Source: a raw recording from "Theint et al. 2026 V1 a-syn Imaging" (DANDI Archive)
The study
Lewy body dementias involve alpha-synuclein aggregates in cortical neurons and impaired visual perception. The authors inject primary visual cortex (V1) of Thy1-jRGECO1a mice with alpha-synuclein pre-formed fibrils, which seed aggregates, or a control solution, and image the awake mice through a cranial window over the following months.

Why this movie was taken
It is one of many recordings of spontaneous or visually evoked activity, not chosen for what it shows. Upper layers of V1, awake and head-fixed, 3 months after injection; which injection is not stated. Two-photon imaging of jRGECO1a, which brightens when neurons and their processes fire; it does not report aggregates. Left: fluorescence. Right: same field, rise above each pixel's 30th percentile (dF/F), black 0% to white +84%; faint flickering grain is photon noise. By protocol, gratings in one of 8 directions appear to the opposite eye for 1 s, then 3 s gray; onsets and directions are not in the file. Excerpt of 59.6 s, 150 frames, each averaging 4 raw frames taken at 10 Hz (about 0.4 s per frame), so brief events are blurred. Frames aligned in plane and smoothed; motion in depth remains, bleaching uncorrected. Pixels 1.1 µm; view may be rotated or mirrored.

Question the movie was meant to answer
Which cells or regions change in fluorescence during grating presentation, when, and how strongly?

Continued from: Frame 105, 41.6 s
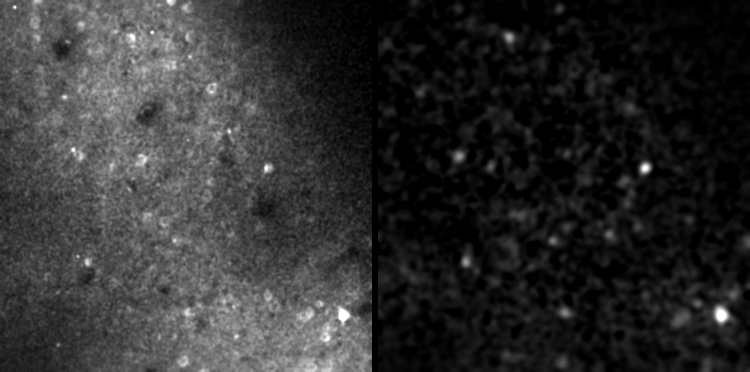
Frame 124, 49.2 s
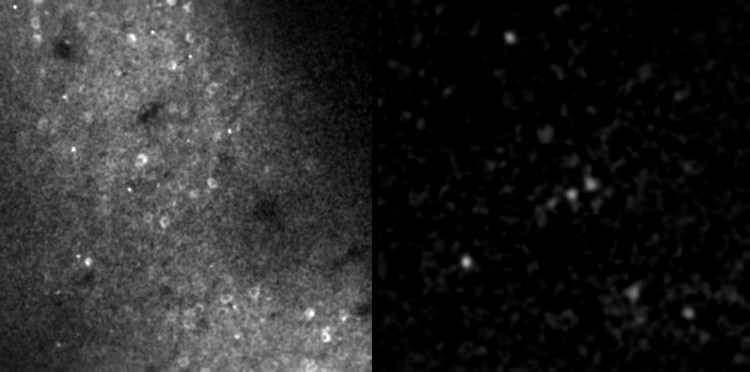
Long and repeated bursts in a few neurons dominate, with two weak grating-timed responses between them. The far-corner neuron is only weakly raised by 42.8 s, but fires again at 44.8, 46.0 and 47.6 s. The neuron between the large dark gap and the flank dims to about +27% at 42.4 s, then rises again and stays above +55% from 43.2 to 45.6 s, so it fires repeatedly. Its return at 42.8–43.2 s comes before the flank's next step, at about 44.4 s, so it is not simply evoked. At 45.2–45.6 s its flank-side neighbour joins it, suggesting shared input. The first then fades over two steps, as calcium clearance predicts.

Neuropil gains about 12% at 44.8 s, just after that step, and again at 47.6 s without one, when a long-firing far-corner neighbour, a lower-cluster neuron and the bright far-corner neuron are active together. That second rise is probably spontaneous or linked to arousal. The next step, at 48.4–48.8 s, brings a smaller rise.

Now neuropil is slightly below baseline, yet two adjacent cells left of the large dark gap, plus a weaker third, are raised, perhaps through local shared input. The neuron beside the small lower vessel gap is raised again just after the step, as before, which fits a visual response.

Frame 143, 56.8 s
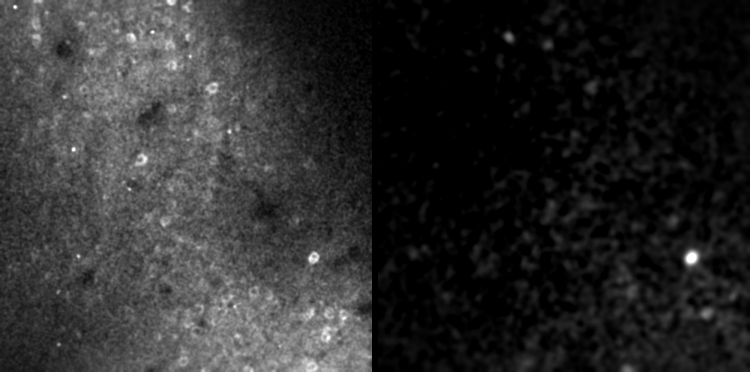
The network drops into a deep dip, then gives only weak shared responses until one neuron fires strongly. By 50.4 s nearly all signal is about 20% below baseline, roughly 2 s after the flank's last step began. Many rings remain with their pattern intact, so neither silencing nor depth motion is established; absorption by blood is another possibility.

At 51.6 s neuropil is back slightly above baseline, and a neuron above the large dark gap is strongly raised, before any new step. The flank steps up at 52.4–52.8 s, and neuropil then gains only about 6%, with the neuron beyond the gap, one below centre and a few others weakly raised. A similar small rise at 55.6 s comes without a step, so it is probably spontaneous. The next step is at 56.4–56.8 s, 4 s after the previous one, and again neuropil gains no more than 6%. Responses to these gratings are weaker than near 28.8 or 40.8 s, which direction, adaptation or arousal could explain.

Now the neuron beyond the gap reaches the display limit, having risen from baseline at 56.0 s to about +43% at 56.4 s. It climbs with the step this time, so it can respond during the grating and not only late.

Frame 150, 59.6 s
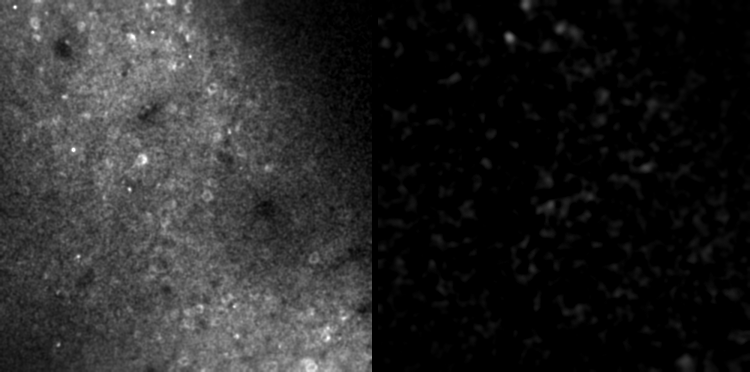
The neuron beyond the large dark gap ends one burst and probably fires another while the surrounding network is quiet. Its signal falls from the display limit to about +54% at 57.2 s and +11% at 57.6 s, a stepwise loss that calcium clearance explains. Its ring returns at 58.4 s and its signal strengthens to about +58% at 58.8 s, while most neuropil is well below baseline. Refocusing could contribute, but the rise outlasts the ring's return, favouring renewed firing outside any broad shared event and without a step in the flank. By 59.2 s it is barely raised, and now only a faint ring remains.

The dip itself reaches about 13% at 58.0 s, again shortly after a probable grating and with rings keeping their pattern. Two neurons below centre rise briefly at 57.2 s, and a few near the top are weakly active at 58.8 s. At 59.2 s neuropil only recovers toward baseline. The flank shows no step, and none would be due before about 60.4 s if the 4 s cycle holds, so this recovery is not a visual response.

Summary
Upper-layer V1 pyramidal neurons fire on input from vision, local circuits and arousal. Calcium entering during firing brightens jRGECO1a and is then cleared, within a fraction of a second in this mouse line (PMC6181368). Here, sparse firing in changing sets of neurons alternated with broad neuropil rises that probably reflect many dendrites and axons active together.

The recording carries a probable stimulus clock. The dark flank brightens every 4 s, near 0.4, 4.4, 8.8, 12.4, 16.4, 20.4, 24.4, 28.8, 32.4, 36.4, 40.4, 44.4, 48.4, 52.4 and 56.4 s, usually for two time points. The step is similar in absolute size in dim and bright tissue, so it is probably stray screen light during gratings. This mouse's recording before a black screen shows no such rhythm. Neuropil follows most steps, strongly near 4.8, 8.8, 20.8, 28.8, 33.2 and 40.8 s and weakly near 24.4, 52.8 and 56.4 s. Rises at 31.2 and 47.6 s are off this rhythm.

Dips often follow about 2 s after a step, deepest at 26.4, 34.4 and 50.4 s (17–20%). Rings dim too but keep their pattern, so field-wide depth motion is not the main cause. Local shifts remain possible, in the far corner and in the upper field around 31–33 s.

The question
Mostly answerable for when, partly for which and how strongly; onset times are inferred, to about 0.4 s. Neuropil changes in the brighter tissue range from slightly negative to about +17% after a step, averaging +5%, and +7% in the lower far corner, where the response is largest; roughly 1.5–2% of this is stray light. Of the 150 sites with the largest dF/F peaks, 32 followed the 4 s cycle (p < 0.01 each, 1–2 expected by chance), against 1 of 150 in the black-screen recording. Twenty-three of them peaked 0.4–1.2 s after the step began. Clear examples are the top-edge neuron, which rose by 40% or more after each of the first eight steps and rarely later, a far-corner neuron that peaked at 28.8 s and a neuron below centre. The strongest bursts, at the display limit of +84%, are not reliably tied to gratings. Direction tuning and the effect of the injection cannot be judged.

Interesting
1. Fluorescence falls below baseline about 2 s after many steps. Suppressed firing or vessels dilating and absorbing light could cause this; in mouse V1, gratings also lower the signal of calcium-insensitive GFP (PMC12119086). Confidence is high for the timing and low for the cause. A calcium-insensitive label or blood-volume imaging would separate them.

2. The neuron beyond the large gap often peaks late in or just after a probable grating (9.6, 21.6, 29.6 s), but rises with the step at 56.4–56.8 s and also fires in quiet periods (7.6, 31.2–32.0, 58.8 s). It may combine a sustained or OFF response with spontaneous firing. Confidence is moderate for late activity and low for the mechanism. Varying grating duration with recorded onsets would test this.

3. Some neurons burst for a second or more largely independently of the cycle: the one beside the oblique gap (31.6–33.2 s), the bright far-corner neuron (38.0–39.2, 46.0, 47.6 s as well as near gratings) and the one between the gap and the flank (42.8–45.6 s). Local coupling, arousal or raised excitability could explain this; a link to alpha-synuclein is only speculation. Confidence is high for the bursts and low for the cause. Tests: tuning maps, running and pupil recordings, correlations in gray periods, and comparison of injected groups with aggregate staining.

